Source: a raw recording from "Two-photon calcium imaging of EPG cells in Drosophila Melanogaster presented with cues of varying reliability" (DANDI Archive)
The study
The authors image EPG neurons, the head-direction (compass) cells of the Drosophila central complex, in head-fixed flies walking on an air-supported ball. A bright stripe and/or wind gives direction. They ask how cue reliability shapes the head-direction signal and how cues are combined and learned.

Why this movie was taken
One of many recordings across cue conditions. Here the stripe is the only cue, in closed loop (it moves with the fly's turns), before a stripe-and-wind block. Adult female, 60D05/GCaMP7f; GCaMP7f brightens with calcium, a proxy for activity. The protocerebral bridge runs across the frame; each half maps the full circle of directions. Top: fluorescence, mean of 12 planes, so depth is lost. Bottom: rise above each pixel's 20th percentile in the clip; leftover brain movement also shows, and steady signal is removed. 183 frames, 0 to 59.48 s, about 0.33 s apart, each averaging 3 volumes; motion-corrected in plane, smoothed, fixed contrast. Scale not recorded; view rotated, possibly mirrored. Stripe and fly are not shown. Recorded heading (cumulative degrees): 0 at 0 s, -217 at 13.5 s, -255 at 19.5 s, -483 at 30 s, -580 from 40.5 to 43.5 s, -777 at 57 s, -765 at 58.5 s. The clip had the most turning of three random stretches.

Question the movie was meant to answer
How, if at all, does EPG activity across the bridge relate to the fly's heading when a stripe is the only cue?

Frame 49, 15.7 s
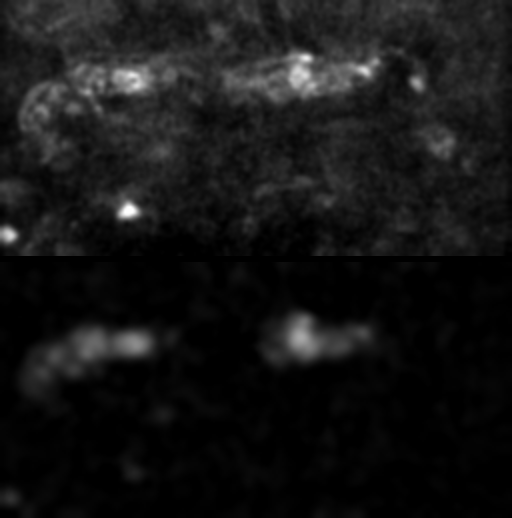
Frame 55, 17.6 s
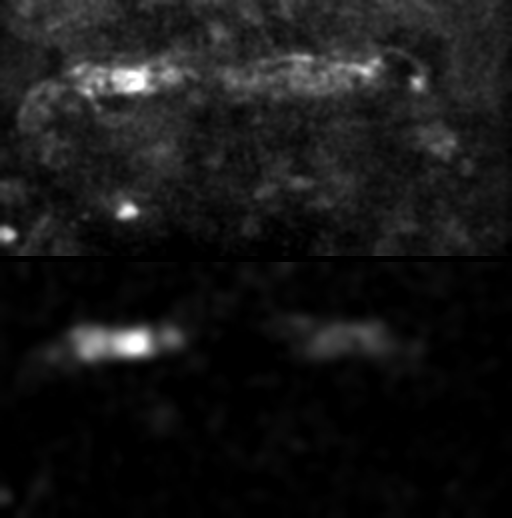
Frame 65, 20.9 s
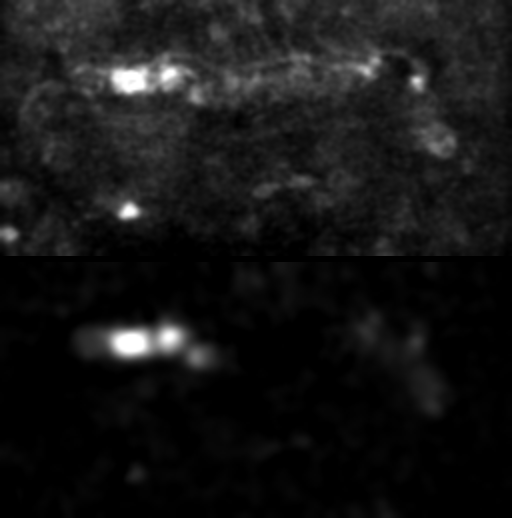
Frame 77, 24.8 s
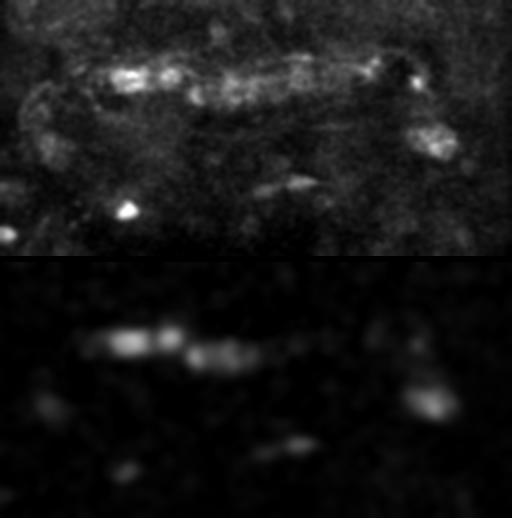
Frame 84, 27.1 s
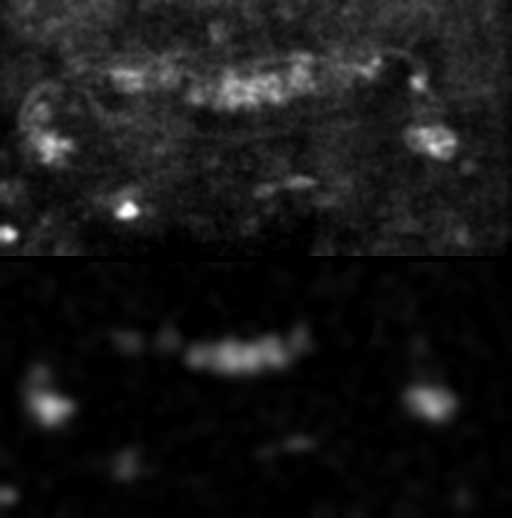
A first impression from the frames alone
The EPG bump switches between two preferred positions in one sector of the ring, on both laps. Seen: near 13.4-17.6 s and 36.9-47.4 s the bump alternates between two recurring patterns. In one, the first half's outer end and the bright inner glomerulus of the second half are active. In the other, the first half's middle glomeruli are strong and the second half is dim. From 45.8 to 46.1 s it falls back by nearly one glomerulus within about one frame interval, then returns by 47.4 s. Recorded heading changes by 15 degrees or less per 1.5 s in these episodes, and is -580 at all samples from 40.5 to 43.5 s. Known: a ring attractor should move its bump smoothly unless the network is uneven or its inputs conflict. Inference: the network may have two locally stable positions here, or stripe and self-motion inputs may disagree slightly and alternate. Turns between heading samples and uneven glomerulus brightness could both exaggerate the swings.

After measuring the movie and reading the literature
Fly compass bump steps quickly through one sector
As one fly turned slowly past one direction on two laps, its compass signal crossed a short stretch in quick steps and once slipped back, but one minute of data cannot tell two resting positions from small unrecorded turns or an uneven read-out.

The tests that would settle the cause could not be run: heading was available every 1.5 s, and stripe position, single-volume phase, separate glomeruli and the rest of the recording were not. What follows is one fly, one minute, two laps.

The compass bump follows heading closely (r 0.996 over 777 degrees). The sharpest reported event is real: at 45.4-46.4 s activity moves back from left middle glomeruli to left outer and right inner ones, then returns. R300 goes 412, 452, 813, 855 while L130 goes 727, 691, 514, 452. The halves agree, and in-plane movement is under a pixel. The size is 30 to 66 degrees depending on read-out.

There is also a thinly occupied stretch. Only 2 of 52 frames in the two windows fall in it, it is crossed four times, and the clip's seven largest pattern steps all occur in this sector. These count for the first reader. Yet only one of the four crossings is backward, and none in lap 1, so alternation on both laps is not confirmed. Above the gap the bump occupies at least two levels (22 and 5 of 37 frames in lap 2), so 'two positions' is too simple.

Is this stability or reading? A two-peak fit is favoured in the chosen lap-2 window (p 0.043) but not in lap 1 (p 0.25). Over the whole clip, equal or stronger two-peak fits arise in 90-96% of surrogates, a weak test. The largest slip has p 0.023 in the window and 0.039-0.084 across the clip. After calibration to heading, fluctuations are 10.4 degrees SD in the sector and 8.1 outside, but calibration hides any repeatable unevenness. A simulated bump that tracks heading exactly reproduces only 13 of the 45 degree offset step.

My preferred account, at about 60%, is ordinary wander plus small unsampled turns, exaggerated where bright glomeruli hand over. The unsampled turns are inferred. The backward crossing spans a recorded 6 degree counter-turn, source heading is smoothed, and freely walking flies turn about 15 degrees in a tenth of a second. Against it, mismatches at 15-16.5 and 39-40.5 s persist at the samples themselves.

Plane averaging mixes glomeruli, depth movement is unmeasured, and clipping flattens the brightest one. Volume averaging should fill a gap rather than make it.

The nearest paper opened, PMC11537979, predicts preferred positions and uneven gain for small rings and sees no apparent signatures in darkness. Bump-heading shifts are known (PMC5440168). What is left is a candidate uneven sector under a stripe, unproven. None of the five other movies tests it.

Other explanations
1. Fixed uneven gain of the network or of the learned stripe map, no true bistability: about 17%. For: on 2 of 2 laps and in 2 of 2 halves the PCA offset steps near heading 125-140 mod 360; observed 67 deg left, 30 right, 45 both, against 33, 0 and 13 in a simulated bump that tracks heading exactly. Against: halves differ twofold; simulation uses one tuning width and preferred headings fitted from the same data; 1 fly.
2. Two locally stable positions: about 10%. For: gap of 2 of 52 frames with 4 quick crossings; lap 2 two-peak gain 8.0, p 0.043 in the chosen window. Against: 1 up-crossing in 2 laps; lap 1 gain 0.4, p 0.25; two levels above the gap; no excess over whole-clip surrogates; PMC11537979 saw no preferred positions in darkness.
3. Stripe and self-motion inputs in conflict: about 5%; no stripe trace, untested.
4. Focus or movement artefact: about 5%. Against: opposite changes within each half matched across halves, shift <1 px. Depth shift is not measured.
Projection, averaging, excerpt: the mean over 12 planes mixes overlapping glomeruli and cannot exclude depth shifts. Averaging 3 volumes should fill a gap, not make one, but can blur short counter-turns. Display clipping of R300 (up to about 24% of its pixels) flattens the bright state and can exaggerate two levels. The excerpt was picked for turning and gives only two laps. I measured bridge signals in the top panel, so the percentile subtraction in the bottom panel is not responsible.

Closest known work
Nearest: PMC11537979 (opened, passages). It predicts for a discrete small ring drift to stereotyped orientations, failure at slow turns and orientation-dependent gain, and reports no apparent signatures in compass neurons in darkness. Same: cells and question. Differs: ellipsoid body, darkness, several flies. Left as new here: at most a candidate uneven sector in one fly's bridge under a stripe, not established.
PMC5440168 (opened, passages): R60D05 compass neurons; larger low-frequency shifts between bump and heading, as previously reported. Same: offset wanders. Differs: no two-state claim in the passages read.
PMC4205811 (opened, passages): rapid body saccades of about 15 deg in freely walking flies; no imaging, not head-fixed.
PMC9286743 (search abstract only): modelled quasi-continuous fly ring attractor.
PMC12321575 (source, opened): smooth bump and offset variance; no switching found.

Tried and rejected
Motion: registration and control regions, no match; depth untested. Two-peak fits: chosen lap-2 window weakly positive, lap 1 negative, whole-clip surrogates negative but weak test. Sector instability: raw PCA, pattern-step and sample-mismatch measures positive; heading-calibrated frame steps negative (5.9 in, 7.2 out). Heading calibration absorbs repeatable warp, so it cannot rule out uneven gain. Exact-tracking simulation explained part of the warp. Other flies: PCA phase unreliable where little of the circle is covered or other tissue enters the mask; in rec_15981992 phase varied SD 28 deg while heading SD was 0.2 deg, in a very dim recording. My earlier view that the lap-2 bump rests between the reader's two patterns was too strong: the middle level fits the reader's first pattern and lies above a real gap.

